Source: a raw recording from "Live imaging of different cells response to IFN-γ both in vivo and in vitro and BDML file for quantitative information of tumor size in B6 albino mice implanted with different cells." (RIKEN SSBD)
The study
Mouse tumour lines carry a two-promoter interferon sensing probe and are imaged in culture and, by whole-body bioluminescence, as subcutaneous tumours in mice. Interferon-responsive elements (GAS or ISRE) drive an mCherry-Akaluc fusion; the constitutive PGK promoter drives nuclear Turquoise-GL as a reference.

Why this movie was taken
It is one of several fields from the untreated arm of a proliferation assay. MC-38 colon adenocarcinoma cells stably carrying ISP-GAS sit in a glass-bottom 96-well plate; no IFN-gamma was added. Two panels show the same 327 µm wide field: DIC left; right, nuclear Turquoise-GL (cyan) and GAS-driven mCherry-Akaluc (red), overlap whitish. Widefield, 40x, one plane, 0.64 µm per pixel. There are 11 frames, nominally 2 h apart (first gap 2.6 h), from 0 to 20.6 h; time since plating is unknown. Single cells cannot always be followed between frames. DIC shading was removed and red lightly smoothed. Red has few counts and is stretched far more than cyan, so visible red does not by itself mean interferon stimulation; brightness is not comparable between movies. No registration, fluorescence background or bleaching correction.

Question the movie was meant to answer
Without added IFN-gamma, how do cell number, cell shape and the two reporter signals behave over about 20 h?

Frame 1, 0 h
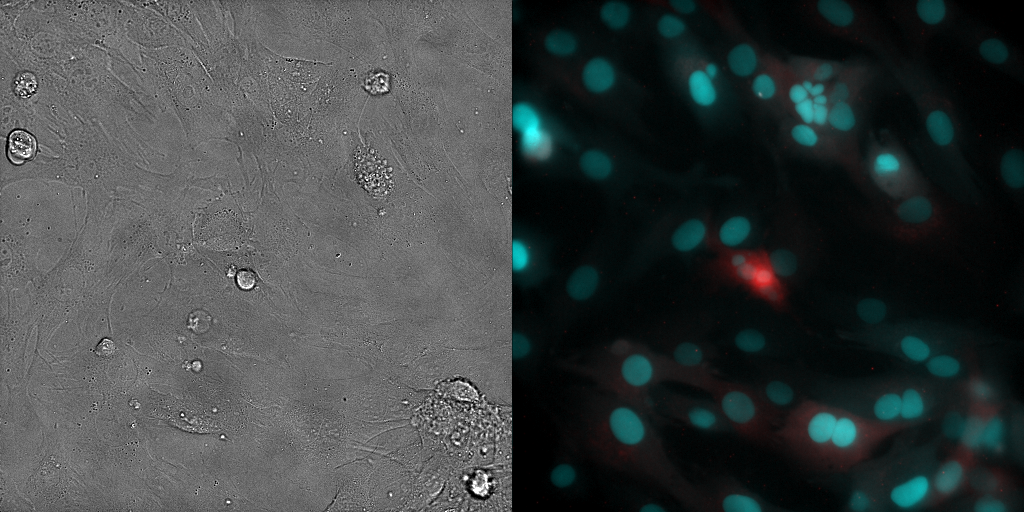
These MC-38 colon carcinoma cells report on their own interferon signalling. When IFN-γ binds its receptor, JAK1 and JAK2 phosphorylate STAT1, whose dimers enter the nucleus and bind GAS elements, here driving mCherry-Akaluc. PGK drives nuclear Turquoise-GL regardless, marking each cell's nucleus. With no IFN-γ added, the movie tests baseline growth and how quiet the GAS promoter stays.

The cells already form a broad, flat, overlapping layer with faint borders in DIC, and roughly 45–50 nuclei are marked. Turquoise varies widely between nuclei, probably through differences in reporter integration, expression or cell thickness.

Division errors have already left their mark: one cell carries a cluster of unequal nuclear lobes, and another area holds two closely paired nuclei. Failed cytokinesis or mitotic slippage could produce these, though fusion is possible. Several refractile round cells may be mitotic, dying or loosely attached; one still frame cannot decide. A granular, vesicle-filled cell has diffuse signal throughout its cytoplasm, possibly from stress.

GAS reporter signal is faint in most cells, but one compact cell stands out. A rounded body overlies it, so leaky expression, spontaneous signalling, or bright dying material all remain possible.

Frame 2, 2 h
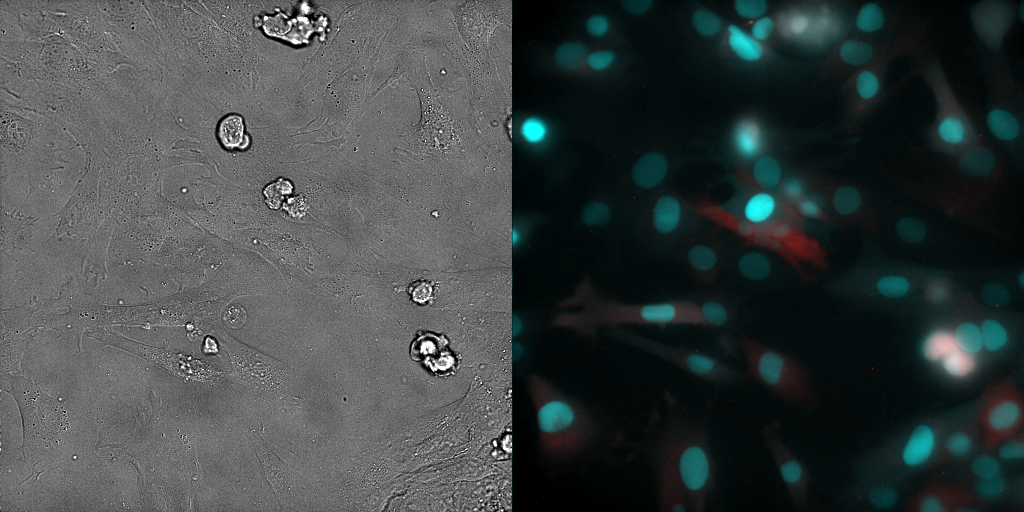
The MC-38 layer stays crowded but its members reshuffle, as expected of motile cells, though the field may also have shifted. Nuclear number looks broadly unchanged, and no division can be identified. Several cells now show long, tapered bodies, suggesting active spreading and crawling.

The GAS-reporter-positive cell probably persists: a cell with similar small, dim nuclear lobes is now elongated, with a frayed edge like lamellae or retraction fibres. This attached shape argues against my earlier idea that its signal was just dying material. Its reporter looks dimmer, perhaps because the cell has flattened, and its nuclear fragmentation suggests an earlier faulty mitosis. Leaky or stress-linked expression remains possible.

The granular cell also seems to survive, now drawn out into a process. By contrast, refractile, blebbed clumps sit above the layer, and one carries blurred signal in both channels, more consistent with dying cells and autofluorescence than GAS activation. The multilobed cell is no longer recognisable; death, detachment and leaving the field are all possible.

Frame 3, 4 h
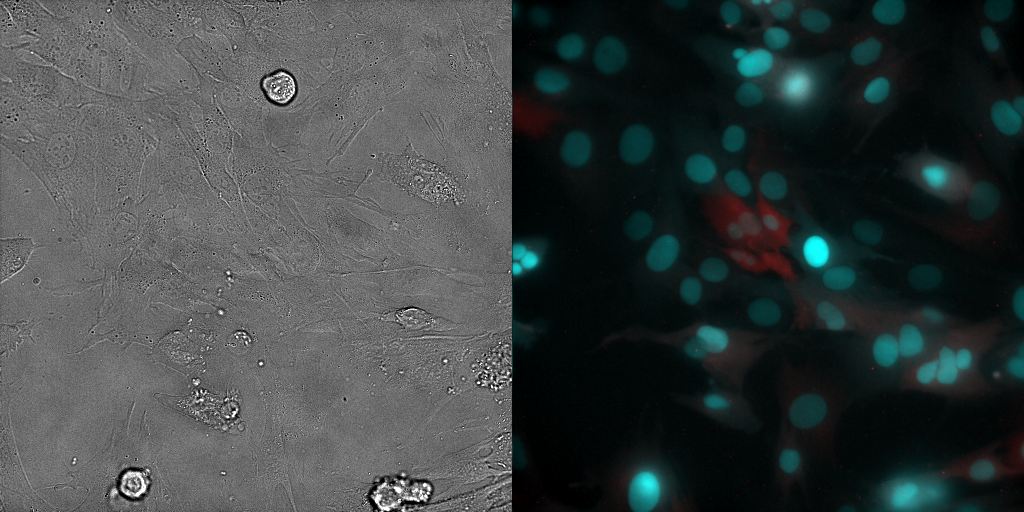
The MC-38 layer keeps rearranging, and its GAS-positive patch now looks like two or three neighbouring cells, because dark clefts divide the reporter signal around separate dim nuclear lobes. Since a similar number of lobes was already there at 2 h, my single cell was more likely overlapping siblings now spreading apart. Late abscission of one multilobed cell is the alternative. Neighbouring cells stay nearly dark, which fits a heritable, leaky expression state better than IFN-γ spreading through the dish, though this is a guess.

The cell with the brightest Turquoise nucleus seems to have crawled off the patch, moving roughly 30 µm relative to its neighbours and extending a thin process. The granular cell has retracted its own process and become compact, perhaps through stress.

Many nuclei share one displacement, so the field shifted. The slightly higher nuclear count therefore cannot be read as proliferation. Multilobed nuclei lie at both side edges, so the lost 0 h cell may simply have been out of view.

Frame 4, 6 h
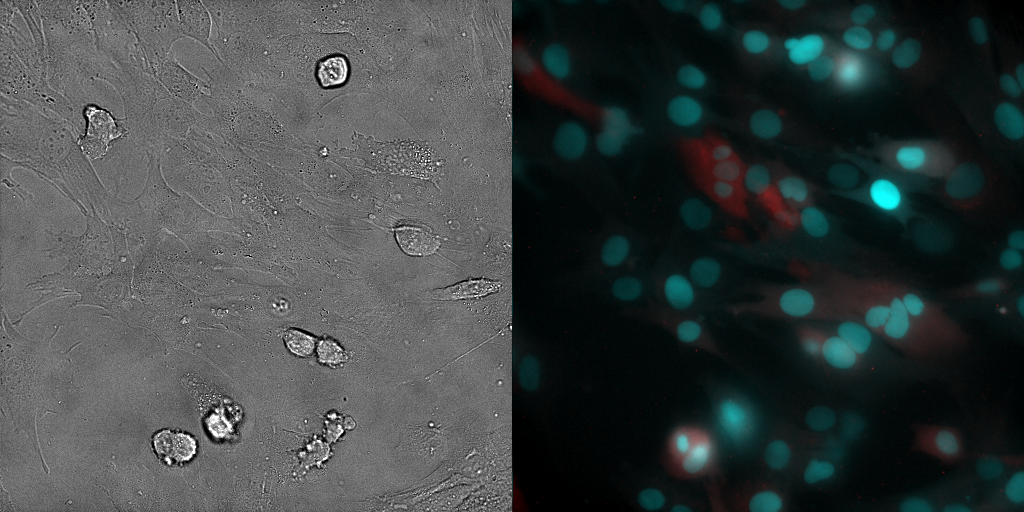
Some MC-38 cells are now probably dividing, though dying cells also round up. A round cell with one bright nucleus at 4 h has a plausible successor in a two-lobed, blebbed body holding two unequal nuclei, which would fit late cytokinesis or fragmentation. Its GAS-reporter signal is stronger than the flat cells', but rounding alone thickens the cytoplasm. Two more rounded cells touch like fresh daughters, but their nuclei cannot be told from the layer beneath.

The multilobed cell stays spread and undivided, so gross nuclear abnormality has not killed it. The closely paired nuclei also stay together, favouring a binucleate cell.

In the GAS-positive patch, three small lobes now lie in one uninterrupted cell body beside a separate positive strip. This corrects my 4 h siblings reading: a multinucleate cell with one neighbour fits better. The brightest-Turquoise cell has probably crawled on, about 60 µm further from them. A second positive cell enters as a long process, suggesting sporadic expression.

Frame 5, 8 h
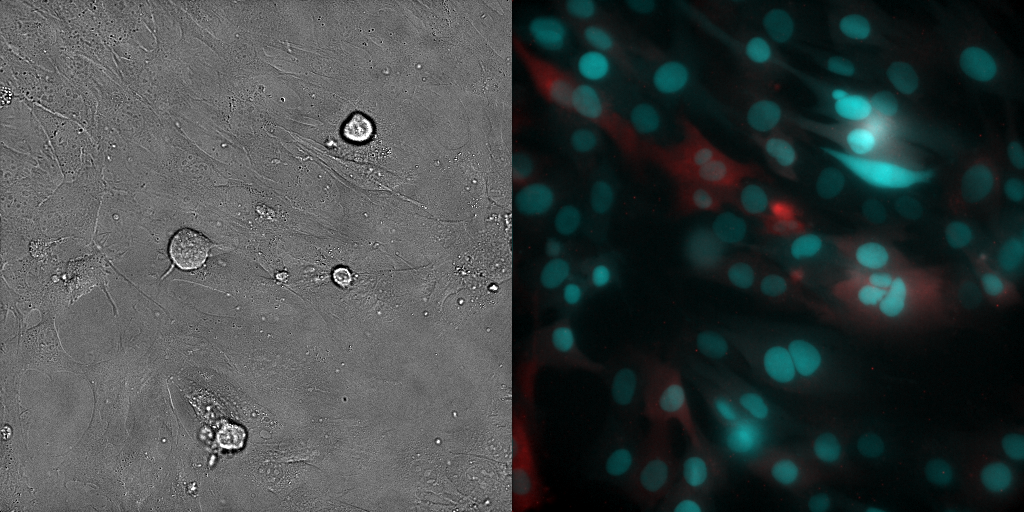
Two MC-38 cells have probably entered mitosis. Nuclear Turquoise stays confined only while the nuclear envelope is intact. In what is probably the brightest-Turquoise cell, the reporter now fills a spindle-shaped body with no nuclear outline. The signal is below saturation, so glare is not hiding a nucleus, and the body holds about as much Turquoise as the nucleus did at 6 h. The reporter has therefore spread out rather than been lost, which fits envelope breakdown. This cell has not rounded, so nuclear rupture remains possible. The second candidate is large, smooth and round, tethered by retraction fibres, with dim, diffuse Turquoise, although defocus could also blur a nucleus.

The earlier mitotic suspects are no longer recognisable; they may have respread, detached or left view. The paired nuclei still travel together, strengthening the binucleate reading, and the multilobed cell survives.

The triple-lobed GAS-positive cell has spread, with one lobe now set apart from the other two. Its neighbouring strip has condensed into a bright, granular body above two small dim lobes, so its stronger reporter signal probably reflects retraction or death, not promoter activation.

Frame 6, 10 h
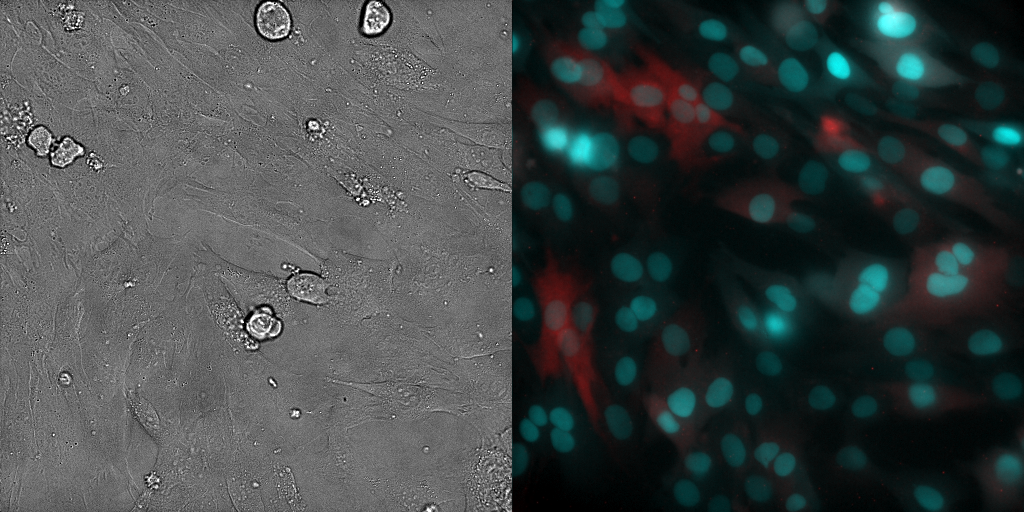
One MC-38 cell has very probably divided. The Turquoise-filled spindle has gone, and two sharply bright, elongated nuclei now lie on opposite sides of its expected place, roughly 55–65 µm away each. Each is smaller than the single nucleus at 6 h (about 200 and 180 against 305 µm²), and together they hold about the same Turquoise. That is what mitosis followed by nuclear re-import in two separating daughters would leave; a chance pair of equally bright neighbours is less likely.

No round body remains where the smooth, tethered cell should be, so it may have respread, divided or detached. Another cell, beside the paired nuclei, has contracted into a smooth ovoid with dim, diffuse Turquoise, a new mitotic candidate. The brilliant touching pair near the edge holds nearly equal Turquoise in each half, as sisters would, but the surrounding blebs also suit death.

The triple-lobed GAS-positive cell has regathered its lobes, so their separation was internal repositioning. Its condensed neighbour stays compact. A positive cell beside it has one smooth nucleus, so leaky expression does not require multinucleation. Most cells remain nearly GAS-silent, and the denser new area prevents judging growth.

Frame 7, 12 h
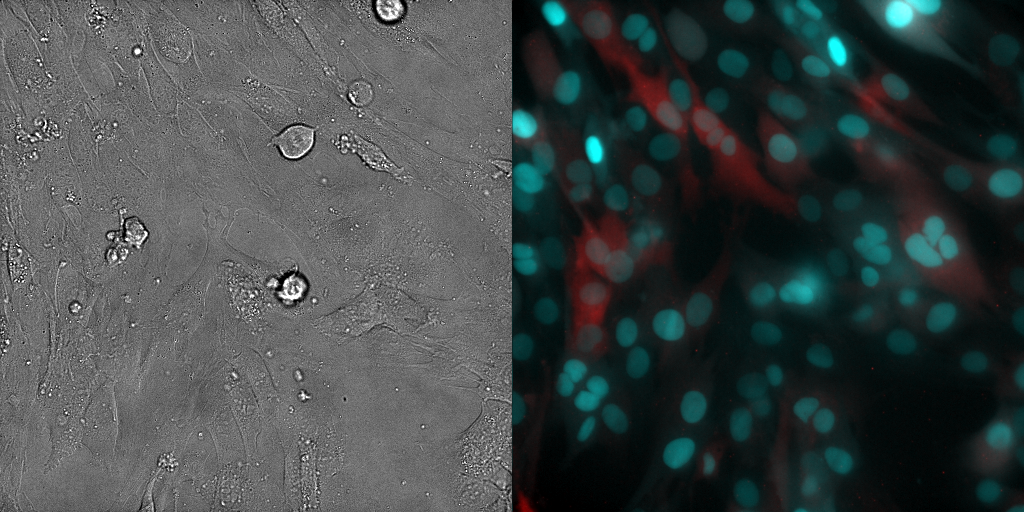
A second division is now well supported. The refractile touching pair from 10 h has gone, and two flat, brilliant nuclei lie about 90 µm apart around its expected place. Each matches one half of the pair in total Turquoise, so two MC-38 sisters have probably respread and moved apart; death would not leave two smooth, compact nuclei.

Beside this, a faulty cell cycle is possible. Near the expected place of the paired nuclei, a cell holds three crowded lobes with a small nucleus beside them. These lobes contain less Turquoise than the pair did, as expected if nuclei had just re-formed after a mitosis without cytokinesis; simple reshaping remains possible. The contracted ovoid has gone, and two small nuclei in freshly spread cytoplasm nearby could be its daughters. The multilobed cell keeps its three unequal lobes, now rotated, as it elongates. Another cell has newly rounded, with tapered tethers and diffuse, dim Turquoise, so it is the next mitotic candidate.

The triple-lobed GAS-positive cell has sent a broad process about 60 µm from its nuclei, so it remains motile. Its condensed neighbour may have respread into bright strips, though an overlapping cell could mimic this. The reporter stays strong in a few cells without spreading through the layer, consistent with sporadic leakiness.

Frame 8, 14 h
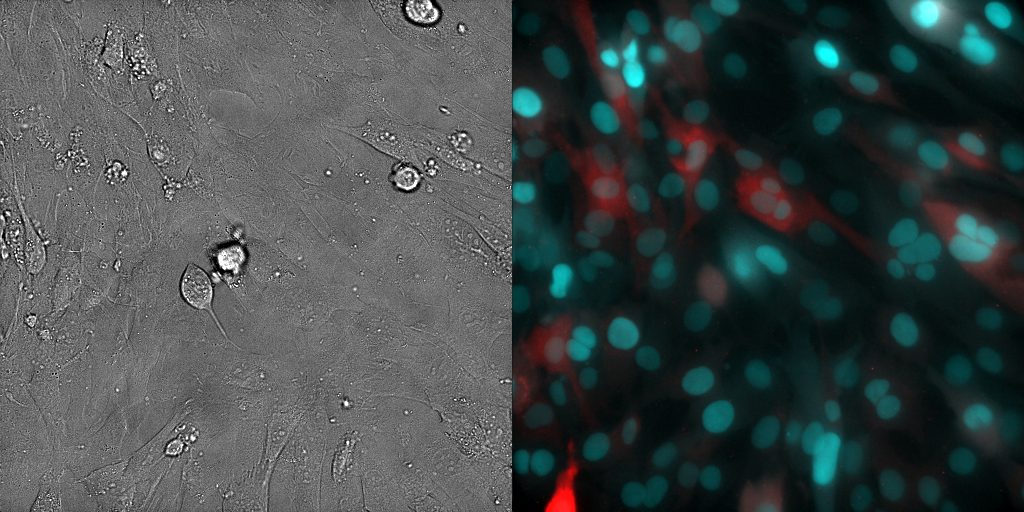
The GAS-positive MC-38 cells are alternately extending and retracting. The triple-lobed cell has withdrawn most of its broad process, gathering its lobes and granular reporter into a compact body with a thinner extension. Another positive cell, with one smooth nucleus and on the far side from the condensed body, has also contracted, concentrating its reporter around the nucleus and tapering arms. The brighter reporter in both probably reflects thicker cytoplasm, not new transcription. The condensed neighbour, which had two small lobes, cannot be picked out with confidence, so its fate is open. The intense positive cell at the edge was barely in view before, so it is not a fresh activation.

The abnormal cluster next to the multilobed cell persists, now as two large lobes and two small nuclei with smooth outlines. Their total area has grown by more than half since 12 h, as nuclei do when they re-import protein and return to interphase. The rounded cell from 12 h is missing from its expected place. A different cell is now teardrop-shaped with a long tether, and both reporters fill it without a nuclear outline. Envelope breakdown in mitosis is possible, but so are retraction and impending detachment.

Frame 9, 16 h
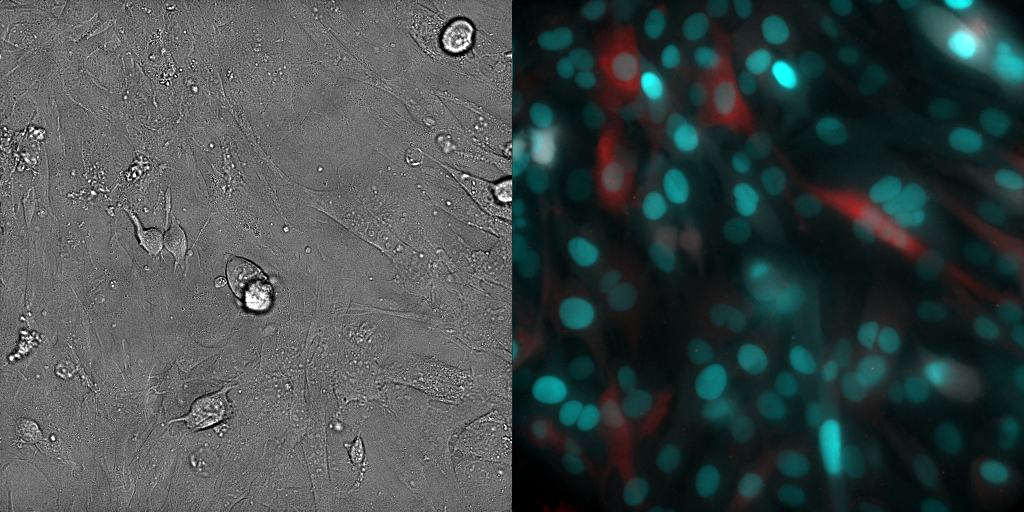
Another MC-38 division has probably completed. The teardrop cell, diffusely filled with both reporters at 14 h, is replaced within about 20 µm of its expected place by two smaller, touching, tapered cells. Each carries about 40% of the teardrop's Turquoise and about 40% of its GAS reporter, and the two match each other closely. That fits an even split of the cytoplasm, with the daughters starting to respread before their reporter has returned to the nuclei. Two neighbours contracting side by side would be unlikely to match in both reporters.

The triple-lobed GAS-positive cell has probably moved almost 100 µm relative to the abnormal nuclear cluster, in the direction its thin process pointed at 14 h. Its body is now narrow and its lobes lie in single file, as if the nuclei were drawn into the advancing process. Multinucleation has not stopped it from migrating.

The clustered nucleus persists, with its two small nuclei now touching, so this abnormal cell is still stable. The bright multilobed cell and the intense edge cell have probably left view, so their loss is not evidence of GAS shut-off.

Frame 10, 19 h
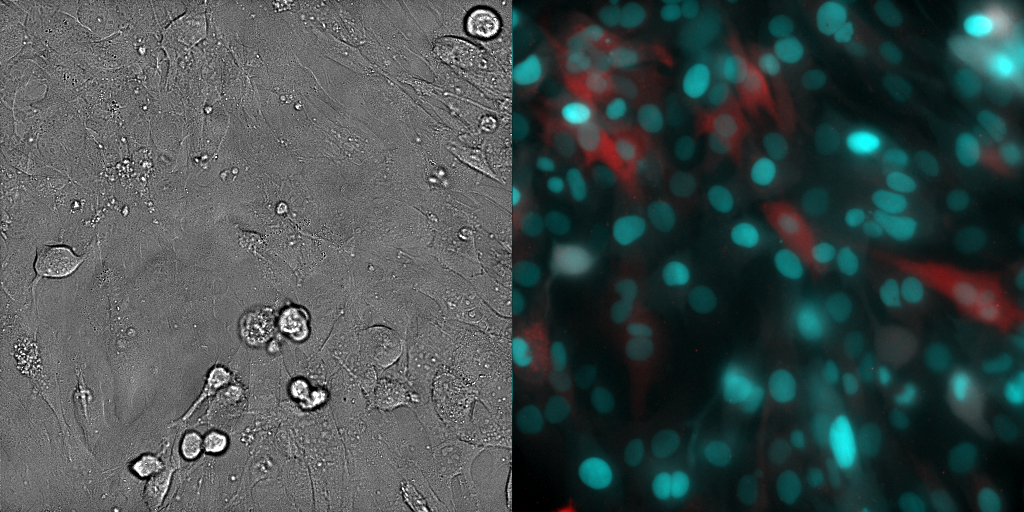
The triple-lobed GAS-positive MC-38 cell is still migrating. It has moved another 75 µm or so relative to the abnormal nuclear cluster, along the process it had extended at 16 h. Its lobes now sit in a broad body with a tapering tail behind, as if actomyosin contraction is pulling the rear forward. The cluster has rotated, and other nuclei now stack against it, so its apparent spreading need not mean the lobes have separated.

The 16 h daughters are no longer recognisable as a diffusely labelled pair. Daughters that respread and re-import Turquoise would lose that look, so this does not count against the division. Several refractile round bodies have appeared, including a touching pair resembling late cytokinesis. Distinct paired Turquoise nuclei do not clearly match them, so death, detachment or drifting debris remains possible. Two better mitotic candidates carry both reporters diffusely without a nuclear outline: a tethered, teardrop-shaped cell, and a smooth domed cell nearly 30 µm wide. Retraction could still produce the first.

Several angular GAS-positive cells carry single smooth nuclei, so strong reporter again does not depend on multinucleation. Their apparent increase could reflect spreading or entry into view, and dark neighbours still argue against a layer-wide interferon response.

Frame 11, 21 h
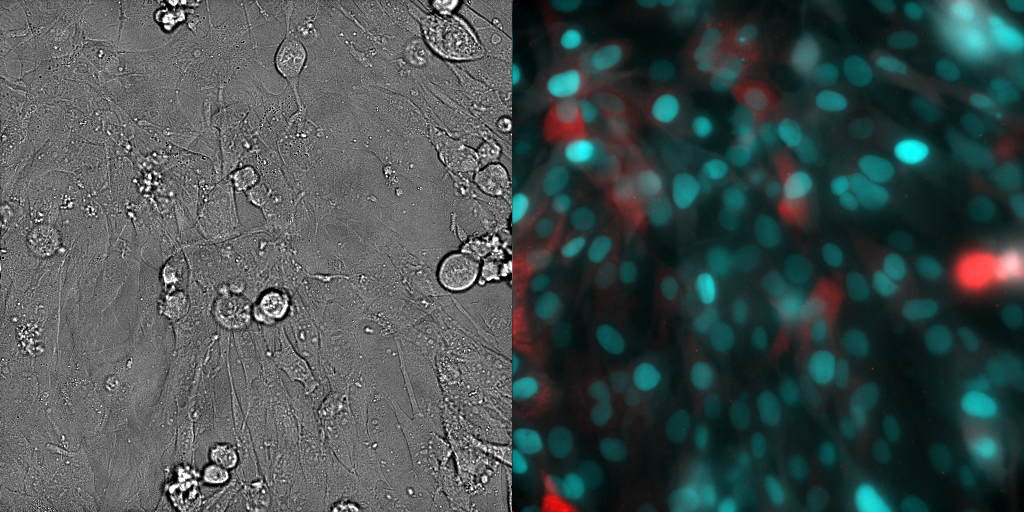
The triple-lobed GAS-positive MC-38 cell has probably stopped migrating and rounded up. A large, smooth sphere about 27 µm across and packed with reporter now lies, relative to the nuclear cluster, within about 10 µm of that cell's last position, and its tail has gone. Mitotic entry would fit, but its lobes are hidden by the glare and a blebbed body touches it, so detachment or early death is equally possible. Thicker cytoplasm and overlying material probably explain much of the brightness, because nearby cells stay dark.

The brightest-Turquoise cell, probably one of the two daughters seen at 10 h, has crawled about 50 µm past the nuclear cluster. Its nucleus has grown from about 200 to 285 µm², as expected through interphase. The cluster keeps two large and two small lobes. The granular and refractile round pair persists unchanged, which argues against cytokinesis. A new ovoid cell with two tethers holds both reporters diffusely and is another mitotic candidate.

The layer now holds roughly twice the nuclei seen at the start. With several probable divisions, proliferation contributes, but the field moved, so part of the rise may be cells entering view. GAS expression remains sporadic throughout.

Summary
IFN-γ receptor signalling activates STAT1 through JAK1/JAK2, and STAT1 dimers switch on GAS-driven mCherry-Akaluc. PGK-driven Turquoise marks nuclei independently. Without added IFN-γ, most MC-38 cells stayed weakly reporting while the layer became more crowded, from about 50 nuclei at 0 h to roughly twice that at 21 h.

The cells were flat, overlapping and motile. A strongly GAS-positive cell, probably the same one seen since the start, showed three nuclear lobes by 6 h. It extended and retracted processes between 8 and 14 h, then migrated with its lobes in single file at 16 h. By 21 h it had probably rounded up beside a blebbed body, through mitosis, detachment or early death.

Three divisions are well supported, each inferred from frames 2 h apart. The brightest-Turquoise cell filled with reporter at 8 h and was followed at 10 h by two smaller bright nuclei that together held the same Turquoise. A refractile pair at 10 h gave two flat nuclei of matching content at 12 h. A teardrop cell at 14 h gave two touching cells at 16 h that shared both reporters evenly. Other rounded or diffusely filled cells (8–21 h) remain ambiguous. Blebbed bodies suggest that some cells died throughout.

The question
The movie answers this partly. Nuclear number rises from 0 to 21 h and divisions occur, so the cells are proliferating, but field shifts and migration prevent a growth rate. Two other untreated fields rose less over the same time, from about 64 to 72 and 94 to 124 nuclei, so the doubling here should not be read as typical. Cells remain mostly flat or elongated, with intermittent rounding and retraction (6, 10, 16, 21 h). Turquoise stays nuclear in most cells but varies widely between them. GAS reporter is strong in scattered cells from 0 h and more are visible later, yet many neighbours stay dark even at 21 h. Averaged over the field, GAS signal rose about in step with Turquoise, as crowding alone would produce. Scattered positive cells also appear in the other untreated fields. That argues against a layer-wide interferon response, although without a treated comparison weak autocrine signalling cannot be excluded.

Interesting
1. Abnormal nuclei are compatible with survival and migration. The triple-lobed cell travelled far, and a cluster of two large and two small lobes probably persisted from 14 to 21 h, perhaps after a binucleate cell passed through mitosis without cytokinesis at 10–12 h. In a sarcoma line, live imaging traced most multinucleate cells to such acytokinetic division (PMC2669054). Confidence is moderate for persistence, low for origin. Membrane and lamin labels with imaging every 5–10 minutes would separate multinucleate from lobulated cells and show their fate.

2. GAS expression is uneven between neighbours. Integration-site leakiness, a heritable state or spontaneous STAT1 activity could explain it. I am fairly sure of the unevenness, unsure of its cause. Sorting and regrowing positive cells, JAK inhibition, STAT1 knockout and IFN-γ blockade would distinguish these. Multinucleation is not required, since positive cells with single smooth nuclei are present by 10 h.

3. Turquoise sometimes fills the cell body. Nuclear proteins such as Ran-GFP disperse through the cell in mitosis (PMC2755469), and the conserved totals make this likely for the 8 and 14 h cells. For the rest, nuclear rupture or dying-cell leakage remain open. A chromatin label, a nuclear-envelope marker and a death dye, imaged in several planes, would test it.

